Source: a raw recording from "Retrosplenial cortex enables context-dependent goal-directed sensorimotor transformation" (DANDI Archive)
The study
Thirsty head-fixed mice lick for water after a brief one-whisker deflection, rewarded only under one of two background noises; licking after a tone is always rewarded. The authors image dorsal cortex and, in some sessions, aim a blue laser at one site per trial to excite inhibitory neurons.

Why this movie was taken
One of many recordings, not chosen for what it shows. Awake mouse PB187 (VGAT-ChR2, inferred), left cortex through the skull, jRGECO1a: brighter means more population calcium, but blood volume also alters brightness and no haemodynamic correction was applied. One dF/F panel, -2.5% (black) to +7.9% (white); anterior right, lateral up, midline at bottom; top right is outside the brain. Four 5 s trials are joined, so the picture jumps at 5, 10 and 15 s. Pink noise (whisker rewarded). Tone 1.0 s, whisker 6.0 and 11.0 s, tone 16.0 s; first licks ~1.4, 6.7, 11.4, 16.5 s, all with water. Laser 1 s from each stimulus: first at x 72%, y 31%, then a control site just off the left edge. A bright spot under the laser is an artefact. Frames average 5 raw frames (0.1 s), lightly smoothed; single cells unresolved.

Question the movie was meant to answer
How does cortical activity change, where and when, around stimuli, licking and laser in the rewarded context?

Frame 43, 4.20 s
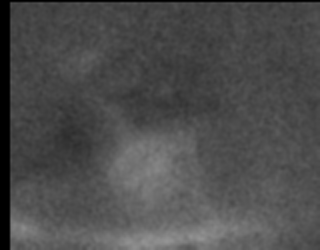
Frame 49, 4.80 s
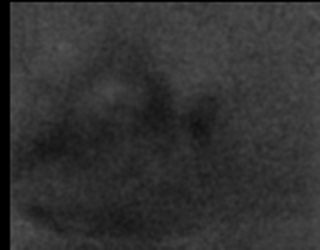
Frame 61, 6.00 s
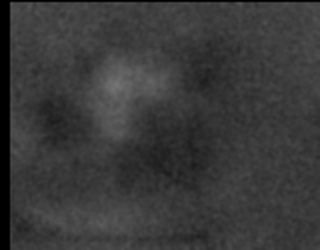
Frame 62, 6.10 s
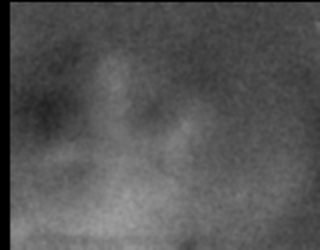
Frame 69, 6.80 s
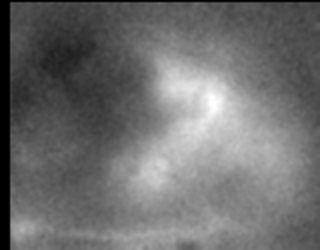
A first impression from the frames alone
Mouth-map to body-map handover about 1.3-1.6 s after the first lick in all four trials. In frames: the lateral focus collapses and the medial patch concentrates posteriorly near 2.9, 8.0, 12.7-13.0 and 18.0 s, despite different cues, start states and laser sites. Inference: a post-reward change from licking to postural, paw or locomotor movement. Trial 3 also has an earlier body surge (11.8 s), so the late handover is a distinct phase rather than the first body activation.

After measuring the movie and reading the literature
Mouth cortex dims while body cortex stays lit
In seven of seven rewarded licked trials of one mouse, a spot in presumed mouth-and-face cortex went dark about 1.35 seconds after the first lick, while a presumed limb-and-trunk patch, already lit around the first lick, stayed bright.

The tests that would settle the biology cannot be run here: there are no last-lick times, no limb video, no body-map localiser and no haemodynamic correction. Two measurements also came out against the wider claim. The only licked trial of another calcium mouse (PB189) shows no handover, since its medial patch falls too. The only unrewarded licked trial of this mouse fails at the fixed lateral position.

What is seen is narrower and firm. A lateral spot near the listed tongue/jaw sensory point is bright during licking. A larger medial patch, where limb and trunk cortex is expected, is already bright within 0.2-0.4 s of the stimulus in 4 of 4 trials. In 4 of 4 trials the lateral spot then drops to half its peak, 1.1-1.4 s after the first lick, losing 3.6-5.1% dF/F, and the medial patch does not fall. In two further movies of this mouse 3 of 3 rewarded licked trials repeat the lateral fall at the same pixels, giving 7 of 7, at 1.35 s (SD 0.17) after first lick against 1.96 s (SD 0.35) after the stimulus. The link to lick latency (r 0.93, p 0.003) weakens to p 0.06 without the slowest trial.

"Handover" overstates the medial side. Its gain is 0.1-2.1% and, compared with other moments of the same trials, ranks from 6th of 19 to highest. Its contrast with its surroundings rises in 8 of 8 licked trials, but in 5 of 8 the surroundings dim. So the body patch outlasts and is unmasked, with at most a mild strengthening.

Could processing have made this? Averaging to 0.1 s (0.15 s in one movie) and smoothing blur timing but cannot create a 1.35 s order. Percentile subtraction is constant in time, and the joins and laser offset fall elsewhere. Clipping affects 12% of lateral pixels in trial 1 only. The first-lick times are approximate, and the trials are excerpts, not a sample. Uncorrected blood volume could supply the small medial rise; one tdTomato trial shows no focal signal at either place.

I infer that licking or drinking winds down while limb, trunk or postural activity outlasts it (about 0.6). A specifically post-reward change (about 0.2) stays open, because the unrewarded trial is ambiguous: its largest drop is some 25 px further forward although the two movies register.

The passages read of the source paper deal with the first few hundred milliseconds and do not describe this. The nearest opened paper, PMC7332290, already reports licking bouts accompanied by hindlimb and whisker movement with cortical signals. What remains new is the order and latency, in one mouse.

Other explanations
1. Post-reward change of behaviour (the reader's): about 0.2, open. 7 of 7 rewarded trials fit. The only unrewarded licked trial is ambiguous: its largest drop is at x196,y79 rather than about x169-189, and images of the two movies register within 0.4 px, so this is a different focus, not different framing. My earlier statement that water is unnecessary is withdrawn.
2. Blood volume or brain movement: about 0.08 for the OFF step, more for the small medial rise. Midline and vessels brighten. In the 1 tdTomato licked trial both ROIs stay within about +/-2% and local contrast within -0.2 to +0.3%; at lick +1.35 s medial changes 0.2->-0.3, lateral -0.8->-0.2. One trial, another mouse, no haemodynamic correction.
3. Laser offset: about 0.02. The fall is 0.6-1.0 s after offset, and 2 of 2 rewarded trials in a no-laser movie show it.
4. Stimulus-locked or lick-locked internal timing: about 0.08. A fixed stimulus clock fits worse (p 0.003, but 0.06 without one trial); a lick-locked timer is not excluded.
5. Mutual suppression of face and body maps: about 0.02, untested; both are bright together in 46 of 51 frames with a bright lateral spot.

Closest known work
Nearest: PMC7332290 (opened, passages): head-fixed mesoscale GCaMP lick task; licking bouts come with large oral-facial, hindlimb and whisker movements and GCaMP signals, with correlation maps around limb and face cortex. Same: licking and body movement share trials and cortical signals. Left as new: the order (face spot off, body patch persisting) and its latency of about 1.35 s, in one mouse.
PMC8285666 (opened, passages): same laboratory, delayed whisker-lick task; orofacial areas fall and limb/trunk areas rise. Differs: before the lick, during the delay.
PMC6859494 and PMC9075950 (abstracts only, not opened): tjM1 encodes licking direction; cerebellar activity ramps before lick-bout termination.

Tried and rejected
Withdrawn: that one movie is framed differently (registration shift 0.4 px or less); that the false alarm shows water is unnecessary; the 8 of 8 lick-locking statistic, which depended on an ROI placed by eye (p 0.009 moved, 0.25 fixed).
Rejected: laser offset (no-laser movie); whole-field blood signal (local contrast, one tdTomato trial); a purely late body activation (patch already active).
Not established: a medial gain beyond ordinary fluctuation (ranks 6/19 to 19/19); repetition in PB189, where lateral falls at lick +1.6 s but medial falls too and the biggest lateral-window drop lies elsewhere (x180,y117, the edge of the search window).
The handover detector was set after seeing the movie; besides the switches it fired at 6.7 s in rec_16214066, near 3.6 s (fixed ROI) in rec_16214045, and twice in PB185.

